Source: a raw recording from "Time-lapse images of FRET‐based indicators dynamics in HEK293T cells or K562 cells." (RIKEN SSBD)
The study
Clustered protocadherins are cell-surface adhesion proteins involved in neuronal self-recognition. Two separately transfected populations of live human HEK293T cells were mixed and imaged 24 h later on a confocal microscope. One expresses mouse protocadherin γB2 with the FRET donor mTurquoise2 in extracellular domain EC1, the other γB2 with the acceptor Venus in EC5. Both lack the intracellular domain. The collection compares original with optimized linkers, and matched with mismatched protocadherin pairs.

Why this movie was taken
It is one of several recordings of the matched γB2 pair with the original (pre-optimization) linkers. It is a single-plane close-up (60x) of one donor-acceptor cell contact. Both panels show the same 27.6 x 7.2 µm field: top, cyan, donor (405 nm excitation); bottom, yellow, acceptor excited directly at 515 nm, so not a FRET channel. There are 60 frames, about 1.05 s apart, 0 to 61.7 s. Between frames 10 (9.5 s) and 11 (10.6 s), a full-power 515 nm pulse was aimed at an undrawn circle 2.8 µm wide, about 84% from the left and 38% from the top of each panel, to bleach Venus. In this assay, donor brightening there would indicate FRET. Lightly smoothed, enlarged 3x, fixed contrast per channel; no drift or fading correction.

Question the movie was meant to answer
Does donor or acceptor signal change at the targeted spot after the pulse, compared with the rest of the contact, and how does each behave over the following minute?

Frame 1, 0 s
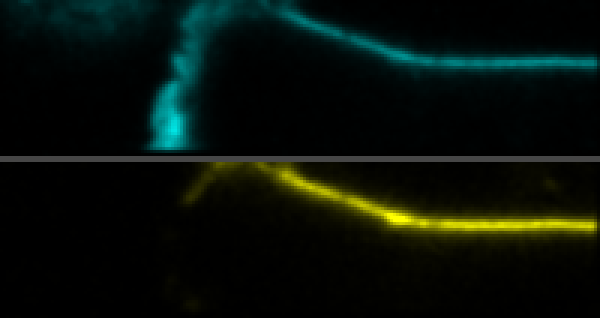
Two HEK293T cells are holding onto each other through γB2 protocadherin, one carrying mTurquoise2 on EC1 and the other Venus on EC5. Structural work on clustered protocadherins shows that matched molecules from opposing cells bind antiparallel through EC1-EC4, while cis dimers form through the membrane-proximal domains, so bound molecules can build a zipper-like array between the membranes. That pairing should bring the donor's EC1 near the partner's EC4-EC5 region, perhaps close enough for FRET. Both constructs lack the intracellular domain, so this tests extracellular adhesion.

Before the pulse, donor and Venus follow the same thin, continuous line along the sloping and straight parts of the contact, as expected if γB2 from both cells has gathered there. Venus is densest at the bend, probably a local cluster or a membrane fold. The donor-rich membrane on the other side has little Venus, so it is probably donor-cell surface outside the Venus contact. Colocalization alone does not show binding or FRET, and the donor's dimmer signal along the contact could reflect expression or membrane geometry as well as quenching.

The pulse will destroy Venus on the straight stretch. Donor brightening there would reveal released energy transfer, and Venus refilling would report how mobile the acceptor γB2 is.

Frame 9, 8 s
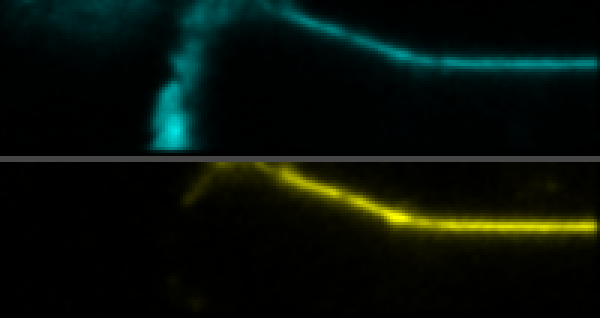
The contact is holding steady before the pulse. Donor and acceptor γB2 stay together along the same line, the Venus-dense bend keeps its place, and donor along the straight stretch changes by no more than frame-to-frame flicker of 1-2%. The adhesion therefore needs no visible remodelling to persist over these 8 s, even without the intracellular domain.

A steady pattern does not mean that the molecules are fixed. γB2 could be diffusing along the membrane or exchanging partners while its average density stays constant, and only bleaching a subset can separate those cases. The Venus cluster or fold at the bend at least outlasts several seconds, so it is not a passing fluctuation. The weak Venus spot beside the straight stretch shifts and blurs slightly; it is probably a vesicle carrying γB2 inside the acceptor cell.

Routine imaging fades Venus slowly, by about 2-3% so far along the whole straight stretch, but leaves the donor unchanged. An abrupt change confined to the target after the pulse could therefore be attributed to the pulse.

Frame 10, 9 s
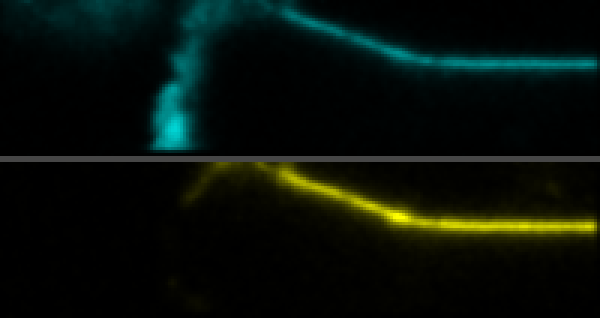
The contact remains at its steady state in what should be the last frame before the pulse. Donor and Venus γB2 still share the unbroken line, and Venus is still concentrated at the bend. Apart from the slow loss of Venus to imaging, the brightness differences along the straight stretch are no larger than the earlier frame-to-frame flicker, so the adhesion shows no detectable gain or loss of γB2.

The weak Venus spot beside the straight stretch has kept its place and roughly its brightness since the start, so it is a persistent structure rather than noise. A γB2-carrying vesicle in the acceptor cell fits, although its cell is inferred only from the side of the contact on which it lies.

This frame gives the reference for the pulse. Venus at the target is intact, so any energy transfer to it is still quenching the donor. If FRET is substantial, the donor should brighten there as soon as Venus is destroyed, while the contact outside the target serves as the control.

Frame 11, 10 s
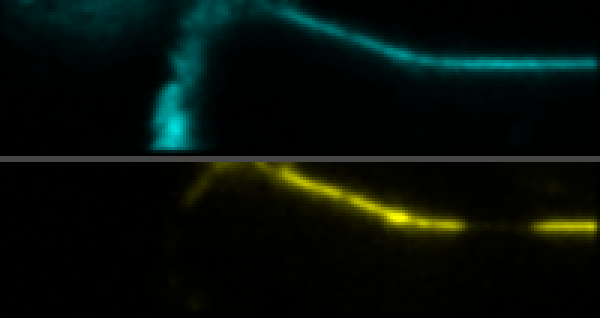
The pulse has destroyed Venus on the targeted straight stretch, and the donor γB2 facing it brightens at once, as expected when energy transfer is released. Acceptor signal falls to about a tenth of its former level across a gap some 3.6 µm wide at half depth, slightly wider than the aimed circle. Within the same stretch the donor rises by about 20%, roughly ten times its earlier flicker, while the contact on either side changes by only 1-2%. About 17% of this donor's emission was therefore apparently being lost to Venus, averaged over bound and unbound molecules.

Such transfer needs EC1 of one cell's γB2 within nanometres of EC5 of its neighbour's, so it supports trans engagement here, even with the original linkers. Strong yellow excitation can brighten cyan proteins or convert YFP to a cyan-emitting form, with 10-15% gains reported for CFP (PMC3072413), so some of the rise could be photochemical; a mismatched pair would test that.

Donor γB2 runs through the gap unbroken, so the adhesion survives and the acceptor has most likely gone dark in place. The gap's edges are steep, so acceptor γB2 has not mixed far along the membrane in this first image.

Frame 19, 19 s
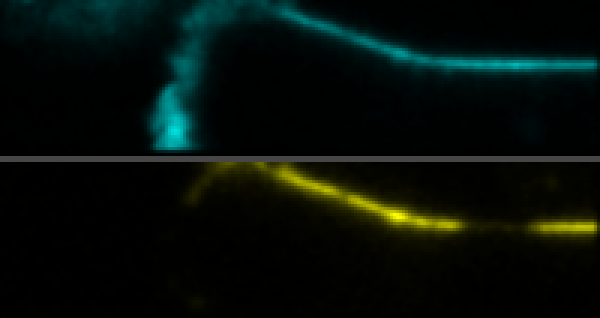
The acceptor γB2 at the contact is nearly immobile on this timescale. Nine seconds after the pulse, the Venus gap is still about 3.6 µm wide, its borders remain sharp, and only a trace of about an eighth of the original signal runs through it. In other systems, freely diffusing membrane proteins typically move about 0.1 µm²/s or faster, enough to visibly blur or partly refill such a gap by now. γB2 is probably held in the trans-bound array, and since these constructs lack the intracellular domain, that restraint need not come through it. A related protocadherin, γB4, forms ordered zigzag arrays between HEK293 cells when its intracellular domain is removed (PMC11830823). Crowding or very slow exchange could also contribute.

The donor line still crosses the gap unbroken and remains about 20% brighter at the target than before the pulse, while the neighbouring contact stays at its earlier level. The released donors have not been requenched, so intact Venus has not replaced their bleached partners.

Meanwhile, the donor-rich membrane away from the Venus contact subtly changes outline, probably from ruffling or folding, while the contact line holds its shape.

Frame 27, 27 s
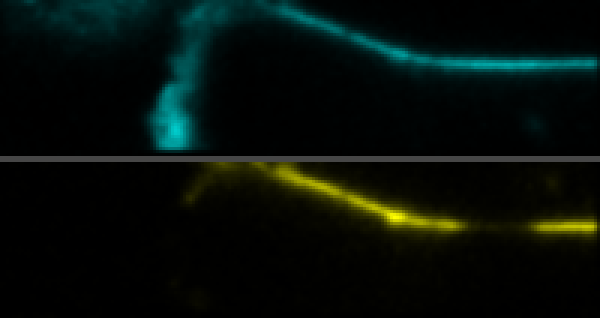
The acceptor γB2 remains largely locked in place: about 17 s after the pulse, the Venus gap is as wide as before and its borders have softened by less than 0.1 µm. At 0.1 µm²/s, molecules would have spread nearly 2 µm in from each edge, so this strengthens the case for restraint, probably by trans-bound arrays, over free diffusion. Little fresh Venus-γB2 has arrived from vesicles either. Donor γB2 mobility remains untested, because no donor was bleached.

Donor at the target holds its rise of about 20%, with no matching change on either side. A lasting plateau is what stable pairing with bleached partners would give; exchange for intact Venus-γB2 would have dimmed the donor again.

A faint donor spot sharpens below the straight contact from about 22 s and persists, on the opposite side from the weak Venus spot. It is probably a γB2-carrying vesicle entering focus inside the donor cell, consistent with each cell holding its own label. The donor-rich free membrane keeps shifting slightly.

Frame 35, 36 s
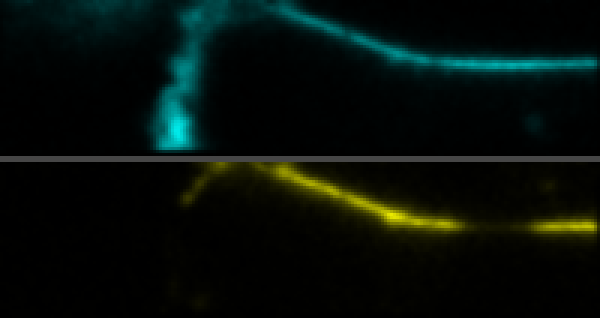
The acceptor γB2 along the straight contact is still held in place. About 26 s after the pulse, the Venus gap is about 3.7 µm wide with borders only about 0.1 µm softer than at first, and only the same faint trace inside it. Lateral diffusion, partner exchange and delivery of new Venus-γB2 all remain too slow to refill it. Donor at the target keeps its rise of about 20%, so the released donors still face bleached partners.

The donor-rich membrane looks livelier. Its middle narrows and a notch deepens, while γB2 signal becomes more concentrated at its lower end. A thin Venus strand overlapping its upper part becomes crisper from about 34 s. Over the same seconds a diffuse donor haze beyond this membrane, probably out-of-focus cell surface, loses about a quarter of its brightness. Together these fit a change in membrane height relative to the focal plane at least as well as folding or ruffling, and need no added protein. The upright contact line, which would look alike at nearby heights, is unchanged. The upper part of the donor-rich membrane may belong to the contact's edge, so my earlier reading of it as lying outside the contact fits best lower down.

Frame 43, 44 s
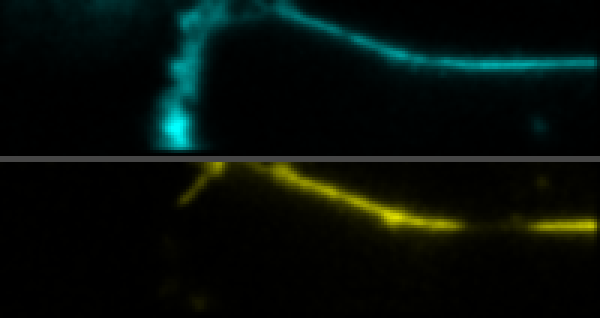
The acceptor γB2 is still held in place along the contact. About 34 s after the pulse, the Venus gap keeps its width of about 3.7 µm and its borders have softened by little more than 0.1 µm. At 0.01 µm²/s, molecules would have spread roughly 0.8 µm in from each edge, so most of this γB2 is probably several times slower still, as expected for a trans-bound array. A faint Venus patch appears beside the far border from about 43 s; it could be a passing vesicle, and it lies off the line, so it is not recovery. Donor γB2 across the gap stays about 20% above its pre-pulse level, with no sign of requenching.

The donor-rich membrane stays notched and beaded, with γB2 signal still concentrated at its lower end. From about 36 s, Venus roughly doubles where its thin strand meets the top edge of the field, probably as contact membrane tilts, gathers or comes into focus there. The diffuse donor haze has meanwhile fallen to about half, which favours a change in membrane height or focus in this area. The weak Venus spot beside the contact recurs in roughly the same place.

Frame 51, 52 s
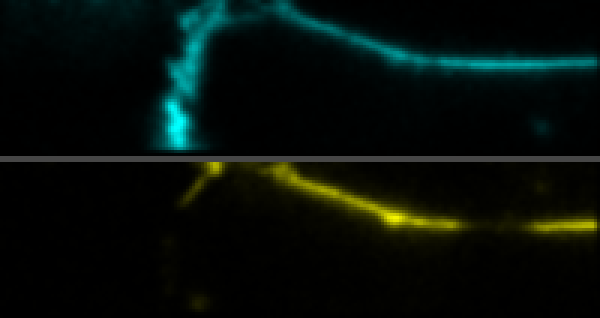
The acceptor γB2 stays almost locked in the contact while the nearby donor-rich membrane keeps changing. About 42 s after the pulse, the Venus gap is still about 3.8 µm wide at half depth with only a faint trace inside, although its borders are now about 0.2 µm softer than at first. Lateral movement and exchange are therefore very slow rather than absent, as expected if trans-bound arrays hold the protein. The faint Venus patch beside the far border recurs until about 49 s, then becomes hard to see. It is probably a vesicle on the acceptor-cell side, yet it leaves no visible refill in the contact.

Donor γB2 at the target remains about 20% above its pre-pulse level while the straight stretch beyond it has not changed, so the FRET release persists.

From about 48 s, the lower end of the donor-rich membrane changes from a rounded bright mass to a narrower, kinked band, with the notch above it sharpening. A thin donor strand bridging the top of this membrane and the contact also becomes clear. The donor cell is probably refolding its surface, or folds are moving into focus; more γB2 need not have arrived.

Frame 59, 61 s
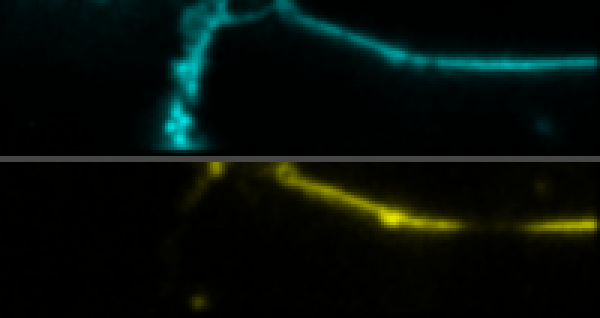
The contact nears the end of the minute with its acceptor γB2 still mostly held in place. About 51 s after the pulse, the Venus gap is about 3.8 µm wide at half depth and its centre is no brighter relative to the fading flanks than expected from traces, but both borders have softened, from about 0.45 to 0.7 µm. That corresponds to a spread near 0.5 µm, or about 0.003 µm²/s, so the acceptor creeps or exchanges very slowly, as a trans-bound array might allow. Donor γB2 across the gap is still about 20% above its pre-pulse level, with the neighbouring contact unchanged, so the FRET release has lasted.

The donor-rich membrane keeps changing: its lower end separates into dimmer beads and the notch nearly divides it. The Venus strand fades from about 55 s, probably as membrane tilts or leaves focus.

A Venus spot beside that lower end becomes about twice as bright over these seconds, on the same side of the contact as the donor spot. It could be acceptor-cell membrane coming into focus or material taken up by the donor cell, so my inference that each cell holds only its own label is less secure.

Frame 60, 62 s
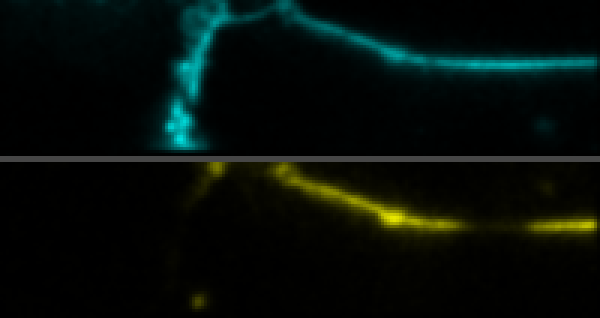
The contact did not measurably change in this last second, and the acceptor γB2 remains mostly held in place about 52 s after the pulse. The Venus gap keeps its slightly softened borders. The notched donor-rich membrane and the Venus spot beside its lower end also persist, with only small brightness differences.

Over the minute, the pulse removed Venus locally and only a few percent returned, mainly at the edges. This fits γB2 restrained by trans-bound arrays without its intracellular domain, although crowding could contribute and no unbound membrane was bleached for comparison. Donor γB2 at the target rose by about 20% with the pulse and has held that level to the end, while the unbleached contact stayed within a few percent. The two cells' γB2 therefore lay close enough for FRET, and the released donors were not requenched by incoming Venus. The size of the rise averages bound and unbound donors, and a mismatched pair would be needed to exclude a photochemical share.

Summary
Two HEK293T cells adhere through γB2 protocadherin. Structural work shows that matched molecules bind antiparallel through EC1-EC4 (PMC5106212) and can build zipper-like arrays. Consistent with this, donor and Venus γB2 shared a thin, stable contact line from 0 to 9 s, with Venus densest at the bend.

By 10 s the pulse had cut Venus to about a tenth over some 3.6 µm of the straight stretch, and donor γB2 there brightened by about 20%, as released FRET predicts. The donor line stayed unbroken, so the adhesion survived. To 62 s the gap hardly refilled and the donor stayed bright; the gap's borders softened from about 0.45 to 0.7 µm, an apparent diffusion near 0.003 µm²/s. Trans-bound arrays probably hold the acceptor without its intracellular domain, although crowding could contribute. Venus elsewhere dimmed gradually, mostly from imaging.

Meanwhile, the donor-rich membrane changed: it narrowed and notched from about 36 s, and its lower end kinked from 48 s and was beaded by 61 s. A diffuse donor haze nearby faded from about 32 s, so part of this is probably a change in height or focus. The contact line itself hardly changed shape.

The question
Yes, both signals change at the target. Venus falls to about 11% between 9 and 10 s and reads only about 14% at the end, while the unbleached contact fades by roughly a fifth over the minute.

Donor rises by about 20% in the first image after the pulse, within the Venus gap to about 0.3 µm, against flicker of 1-2% and almost no change elsewhere. It then stays level for 51 s. This indicates FRET, with about 17% of donor emission apparently lost to Venus before the pulse, averaged over bound and unbound molecules. Two other contacts with the original linkers rose by about 14-25%, and three with optimized linkers by 29-41%. That linker dependence argues against a purely photochemical rise, though strong yellow excitation can brighten cyan proteins (PMC3072413). Mismatched pairs and donor-only cells would measure that share.

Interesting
First, acceptor γB2 barely moves without its intracellular domain. Tail-less E-cadherin, by contrast, keeps only the immobile fraction of a non-binding mutant, about a third (PMC4728362), whereas tail-less γB4 forms ordered zigzag arrays between cells (PMC11830823). Trans-binding with cis-assembly may be enough to immobilize γB2. I am confident of the slow recovery but only moderately of the cause. Bleaching non-contact membrane and cis- or trans-binding mutants, with longer recordings, would test it; bleaching the donor would show whether both partners are held.

Second, the lasting donor rise is independent evidence for stable pairing: exchange of bleached for intact partners should have requenched the donor, and it did not. Confidence is moderate, because only about a fifth of the signal reports it. Longer recordings would give the exchange rate.

Third, a Venus spot near the donor-rich membrane's lower end, faint at 0 s, brightens at least four-fold from about 36 s to the end, on the same side of the contact as the donor spot. It could be γB2 taken up by the donor cell, or simply acceptor-cell membrane entering focus. Confidence is low. Z-stacks, cytoplasmic cell markers, endosome labels and endocytosis inhibitors could distinguish them.

